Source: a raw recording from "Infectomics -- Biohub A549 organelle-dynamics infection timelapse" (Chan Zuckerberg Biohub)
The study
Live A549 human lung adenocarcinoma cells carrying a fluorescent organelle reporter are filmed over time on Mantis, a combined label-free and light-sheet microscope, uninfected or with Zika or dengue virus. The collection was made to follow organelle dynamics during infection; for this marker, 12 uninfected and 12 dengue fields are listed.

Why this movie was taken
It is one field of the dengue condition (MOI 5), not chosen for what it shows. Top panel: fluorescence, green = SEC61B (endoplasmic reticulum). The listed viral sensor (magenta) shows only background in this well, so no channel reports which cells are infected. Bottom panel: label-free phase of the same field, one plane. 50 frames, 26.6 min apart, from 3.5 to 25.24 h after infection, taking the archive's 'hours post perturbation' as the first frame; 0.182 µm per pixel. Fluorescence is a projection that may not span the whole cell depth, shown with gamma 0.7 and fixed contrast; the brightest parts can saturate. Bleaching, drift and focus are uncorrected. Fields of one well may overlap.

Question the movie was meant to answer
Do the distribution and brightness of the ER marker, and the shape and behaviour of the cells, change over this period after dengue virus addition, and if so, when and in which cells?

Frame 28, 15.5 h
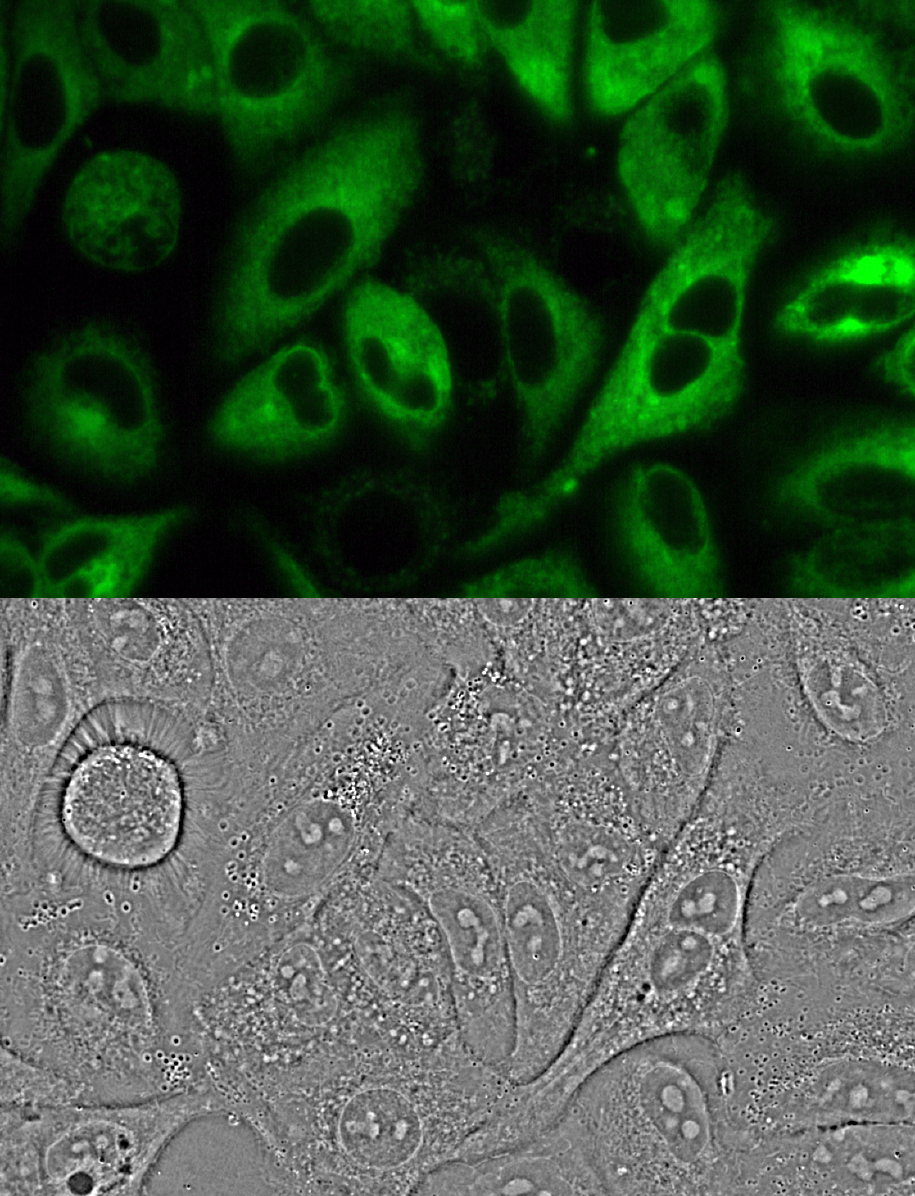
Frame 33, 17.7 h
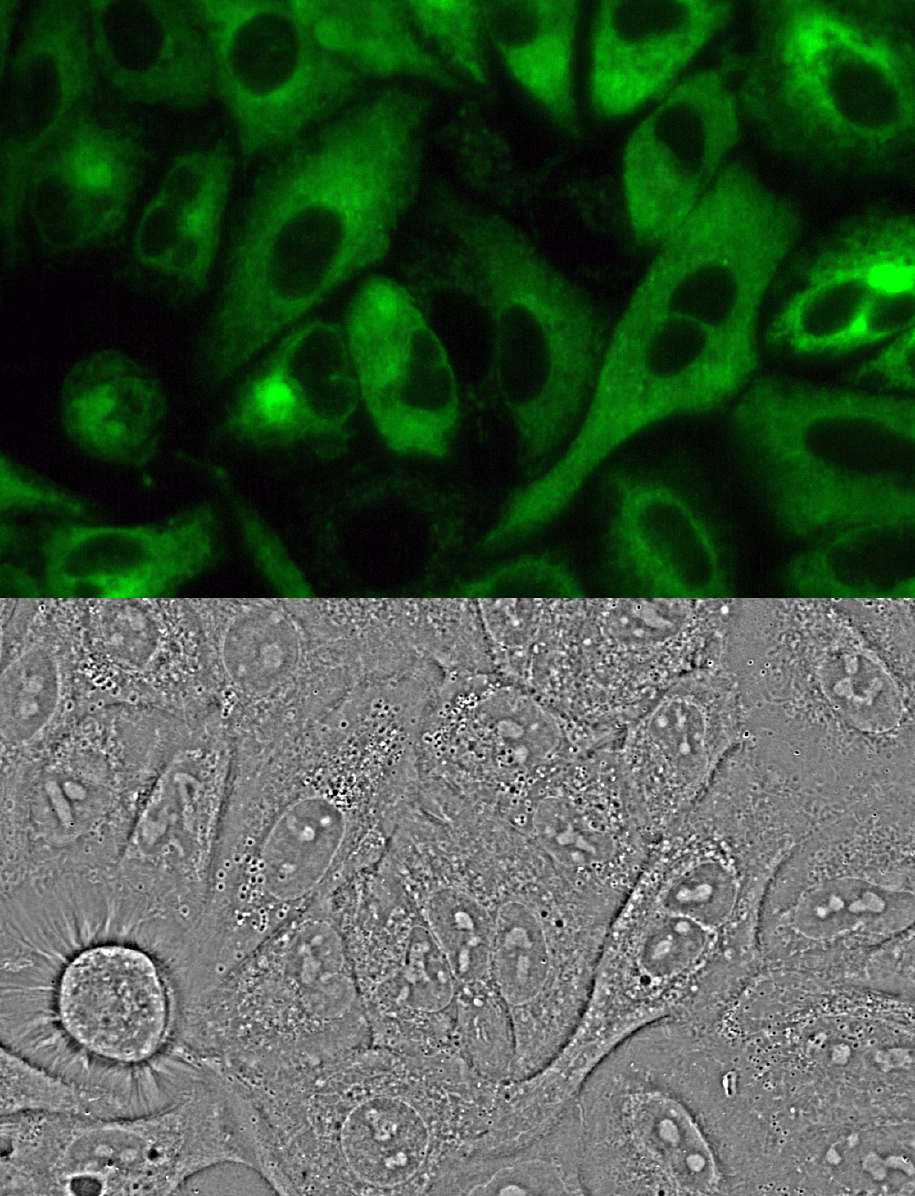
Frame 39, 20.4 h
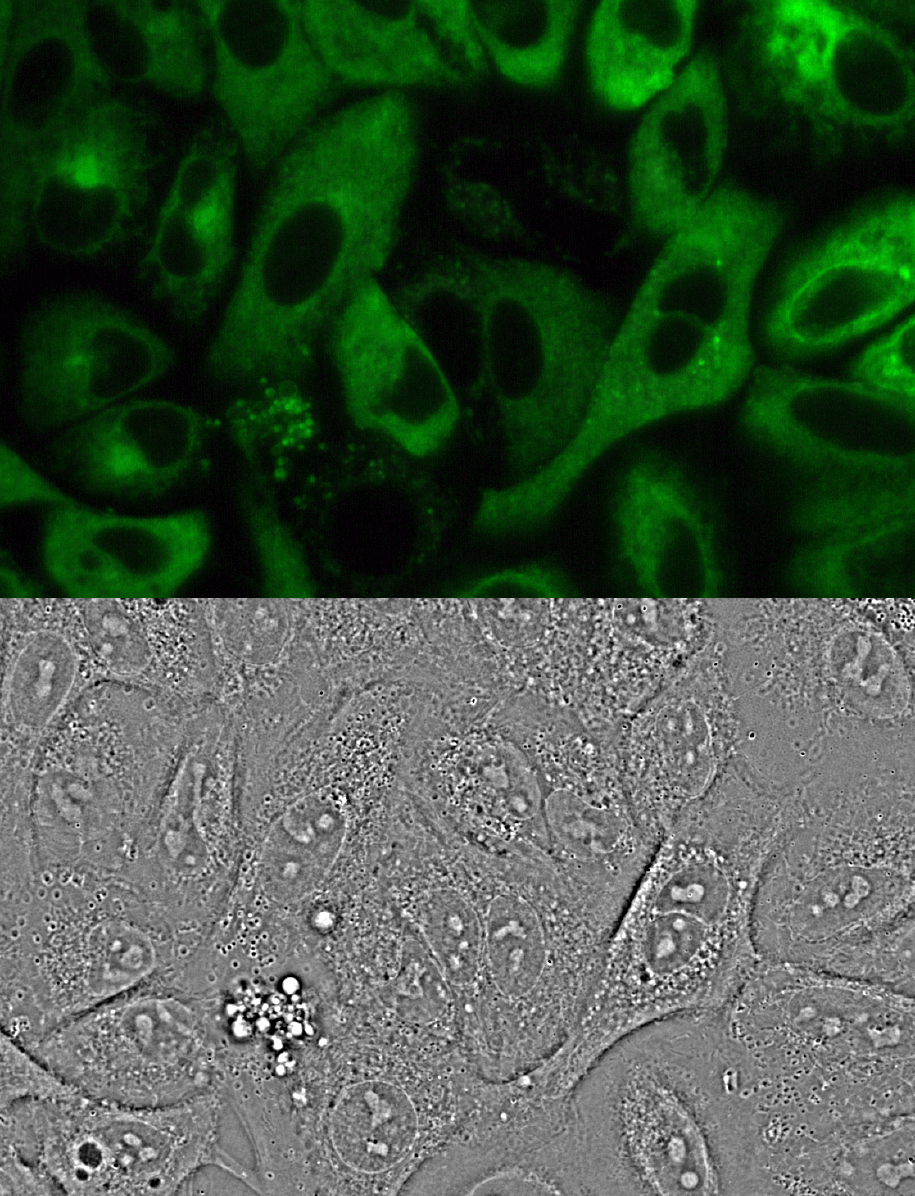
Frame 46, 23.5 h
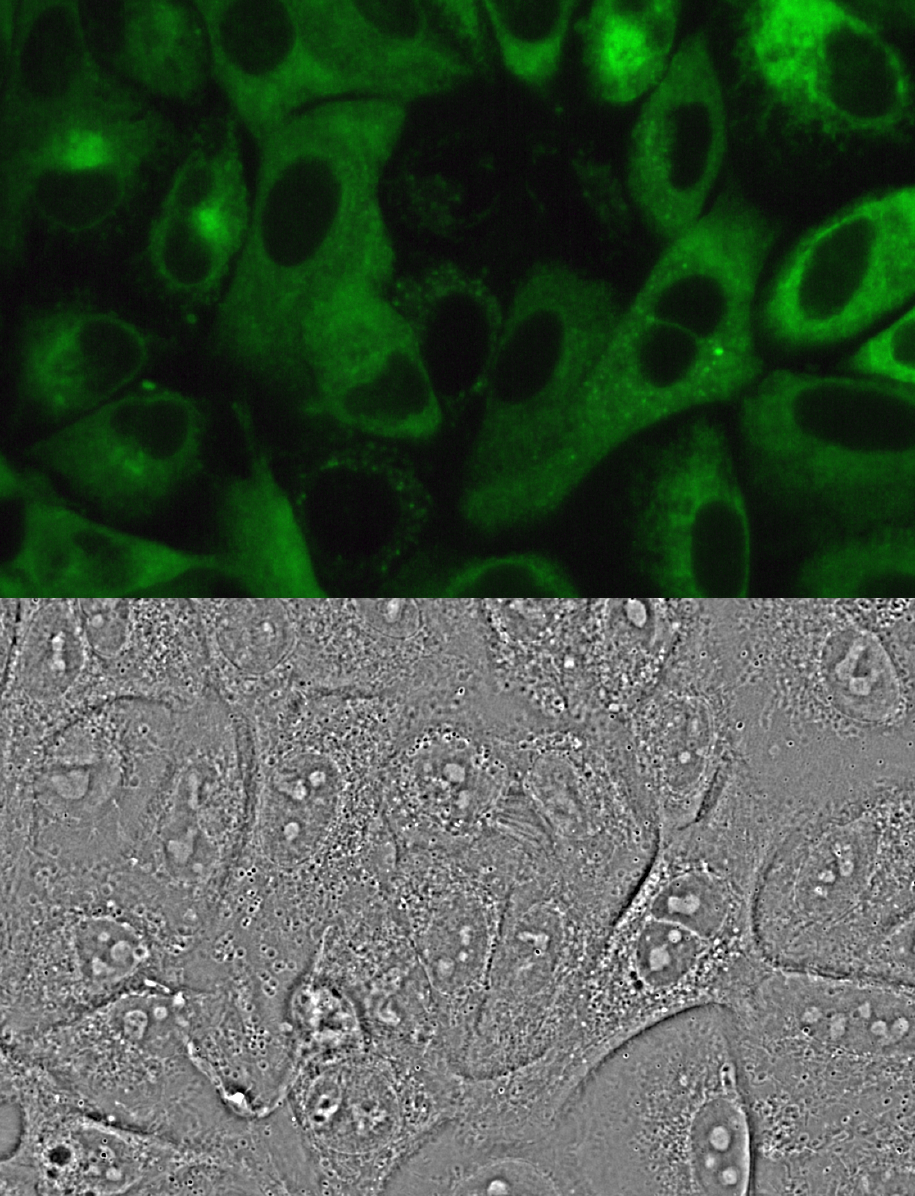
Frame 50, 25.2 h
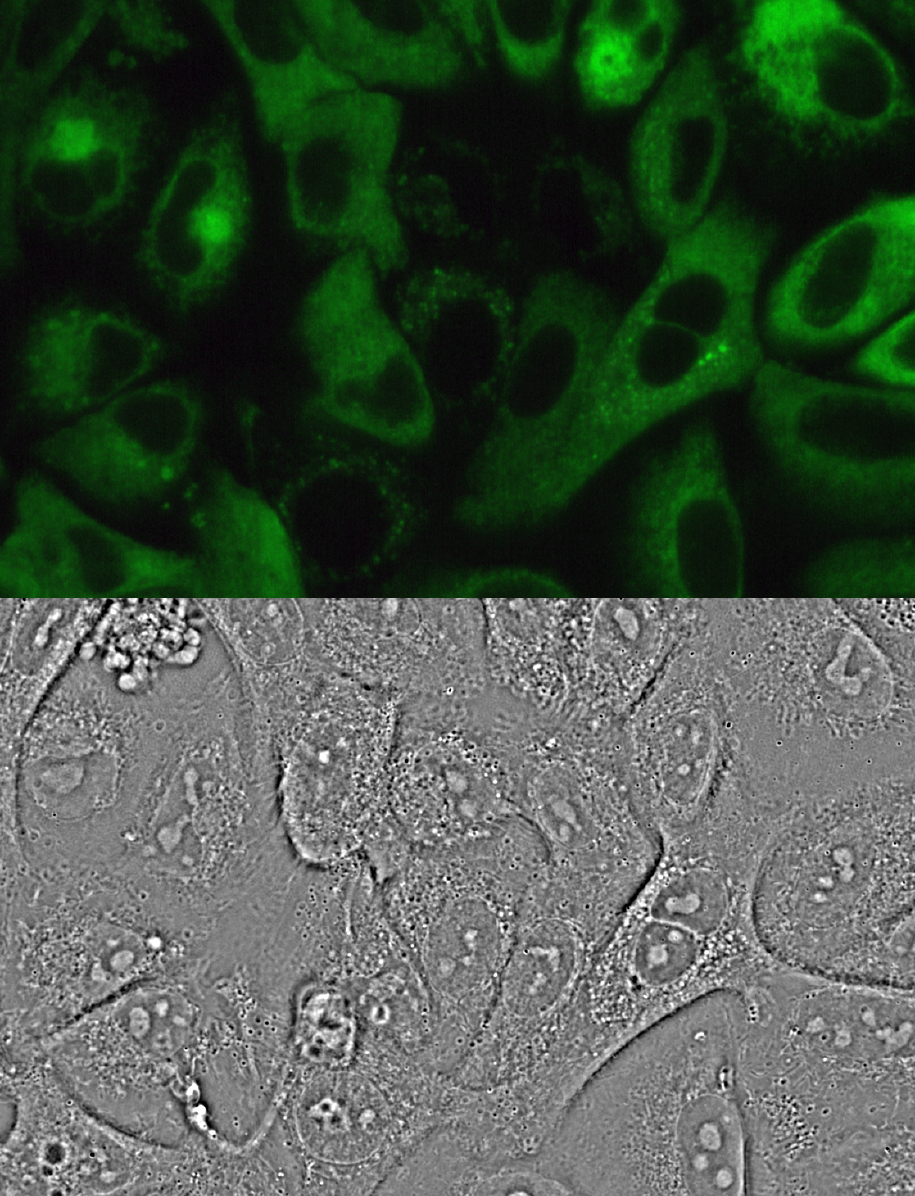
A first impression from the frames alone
Both sisters of one division build similar, persistent juxtanuclear ER foci within about an hour or so of mitotic exit. Seen: the mother has a fairly even ER and a smooth nucleus at 15.0 h, rounds at 15.5 h and divides at 15.9 h. Both daughters have diffuse ER at 16.4 h and distinct SEC61B foci in a nuclear indentation by 16.8-17.2 h, and these last to 25.2 h. The dense-ER state is thus paired between sisters, absent in the mother and stable for over 8 h. Notes from the same collection report no such focus in daughters of five uninfected divisions. Inference: mitosis may let scattered viral membranes coalesce at the centrosome as the ER re-forms, or infection inherited by both cells may surface in synchrony. A centrosomal ER clustering state unrelated to virus is also possible.

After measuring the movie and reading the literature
Newborn sister cells both pack ER beside nucleus
In one division in a dengue-exposed culture, both daughter cells gathered endoplasmic reticulum into a compact spot beside the nucleus within about an hour and kept it for over eight hours, but this lasting pairing was seen in only one of five sister pairs followed, and whether virus or cell division causes it is untested.

First, what is missing. The claim needs an infection readout for these cells, a centrosome marker, and a sister-versus-unrelated-cell comparison. The first two do not exist for this well; the third was not run and the pairs are too few. Cause and mechanism are therefore untested.

Seen. A broad, dim cell at the far left rounds at frame 28 and divides at 29. Both daughters have a broad juxtanuclear ER zone at 30, a compact SEC61B focus in a nuclear indentation by 31, and keep it to frame 50, more than 8 h. The mother's brightest ER is 1.4-1.6 times its surroundings over 51-91 µm²; the daughters' is 2.2-4.0 times over 16-39 µm² from frame 32, while the field dims. The mother was not wholly even: her brightest zone was already shrinking. In 0 of 7 uninfected daughters (4 divisions, 2 fields) did contrast reach 2 at a printed frame, but they too gather ER beside the nucleus, broadly, with values up to 1.96 that overlap the frame-30 state.

The full pattern was seen in 1 of 5 dengue sister pairs followed. The lower-left pair both become compact within about 2 h but lose it by the end, and their mother had already built a focus in interphase. The central pair is discordant, and the focused sister dies. The C4 pair condenses together some 6 h after division and then relaxes. The pair in the second B2 field has one focus and one edge lobe. Mitosis is thus not required and pairing is not a rule.

An automatic count of compact foci ends higher than it began in 3 of 3 dengue fields (5.5, 4.4, 2.0 per frame in the last block) and shows no lasting rise in 3 of 3 uninfected fields (0.9, 0.5, 0.4). But this is two wells against one, one control has a bump of 1.7, and the detector was tuned after looking. In C4 nearly every cell is sensor-positive, yet foci are fewest. A thickness effect of the projection cannot be excluded.

Inferred. The best reading, about 55%, is dengue-associated perinuclear ER condensation reached together by two cells of equal infection age, with ordinary post-mitotic gathering helping it appear early.

Literature. No paper accompanies the record. The nearest opened paper, PMC10754076, reports perinuclear concentration of ER by flaviviruses, dengue included; PMC8699624 adds a centrosome-associated Zika viroplasm and PMC9640912 rising perinuclear ER in live dengue infection. What remains new is one well-resolved sister pair.

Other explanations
1. Mitosis itself coalesces scattered viral membranes at the centrosome (about 15%). For: contrast about 1.5 becomes over 2.2 soon after exit; the lower-left pair also both exceed 2 by frames 37-39, about 1.5-2 h after division. Against: foci form without mitosis; the lower-left mother already had one; C4 sisters condense about 6 h after division. No centrosome marker: untested.

2. Normal post-mitotic ER clustering (about 15%). For: uninfected daughters have early juxtanuclear lobes, contrast up to 1.96, overlapping the frame-30 state. Against: 0 of 7 become compact; all scored lobes stay at 42 µm² or more.

3. Stress, pre-death contraction or a well effect (about 15%). For: the focused central daughter fragments at about frame 36 (movie sheet; debris); only one control well. Against: the two sisters stay spread and alive over 8 h.

Synchrony between sisters as a rule: not tested, with mixed counts in the main movie. Far-left pair: both compact and lasting. Lower-left pair: both compact briefly (upper 2.21 / 24 µm² at 37, 1.91 / 33 at 41; lower 2.57 / 24 at 37, to 2.21 / 11 at 47, 1.47 / 59 at 49). Central pair: discordant; left 1.7-3.2, 14-30 µm² from 28, right mostly 1.4-1.9, 30-120 µm², although the right had 2.63 / 44 at 26 and 1.91 / 30 at 33.

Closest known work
Nearest, PMC10754076 (opened, passages): flaviviruses concentrate host ER into perinuclear main replication compartments of 50-300 µm², with smaller clusters below 50 µm²; formation rises from 16 h; DENV stated to behave similarly. Same: perinuclear ER concentration, similar hours. Differs: mainly Zika in HeLa, merging of many clusters; searching it for mitosis/daughter terms returned no passage on division. What is left as new: one sister pair in which the compact state starts within about an hour of division and lasts.

PMC8699624 (opened, passages): Zika ER condenses into a compact viroplasm by 24 h, closely associated with the centrosome; the few mitotic cells look normal. Differs: Zika, no sister fate in the passages read.

PMC9640912 (opened, passages): live DENV-infected cells show protease-reporter translocation from about 8 h and rising perinuclear ER signal, not in mock. Differs: U2OS, no daughter-cell analysis in the passages read.

PMC11915877 (not opened; abstract): JEV NS1 concentrates perinuclear ER.

PMC13337110 (not opened; abstract): in mitosis, tubular ER gathers around centrosomes; framed as ordinary cell biology.

No paper on sister-paired flavivirus ER foci was found; the searches were few and limited to titles and abstracts.

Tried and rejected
Not run, because all 40 calls are used: sister-versus-unrelated correlation (too few pairs as well), a threshold-sensitivity test and one-by-one review of the call-40 detector, scoring every division, and opening the other listed movies. Cannot be run on these data: infection status of these cells, viral protein or dsRNA stain, centrosome position.

A contrast-only detector picked nuclear edges, debris and isolated cells. It still rose at the stricter cut in dengue (4.2 to 16.9; 2.7 to 10.6 per frame) against controls (3.9 to 3.7; 4.8 to 6.5, a small rise). It was replaced by one adding brightness, surroundings and area limits.

Could processing produce it? All 50 frames were used, with no averaging or splicing. Bleaching, saturation and duplicates do not explain the foci. The projection may make a thick juxtanuclear region look dense, and this cannot be excluded without the z-stack; phase shows the daughters spread again from frame 31. The ring measure is inflated in small cells where the ring reaches nucleus or background (as probably in the central right daughter, 2.63 at 26); uninfected daughters measured alike stay at or below 1.96. Gamma was inverted from the stated 0.7.

The first reader's note that uninfected daughters show no focus is only partly upheld: they show a broad lobe.

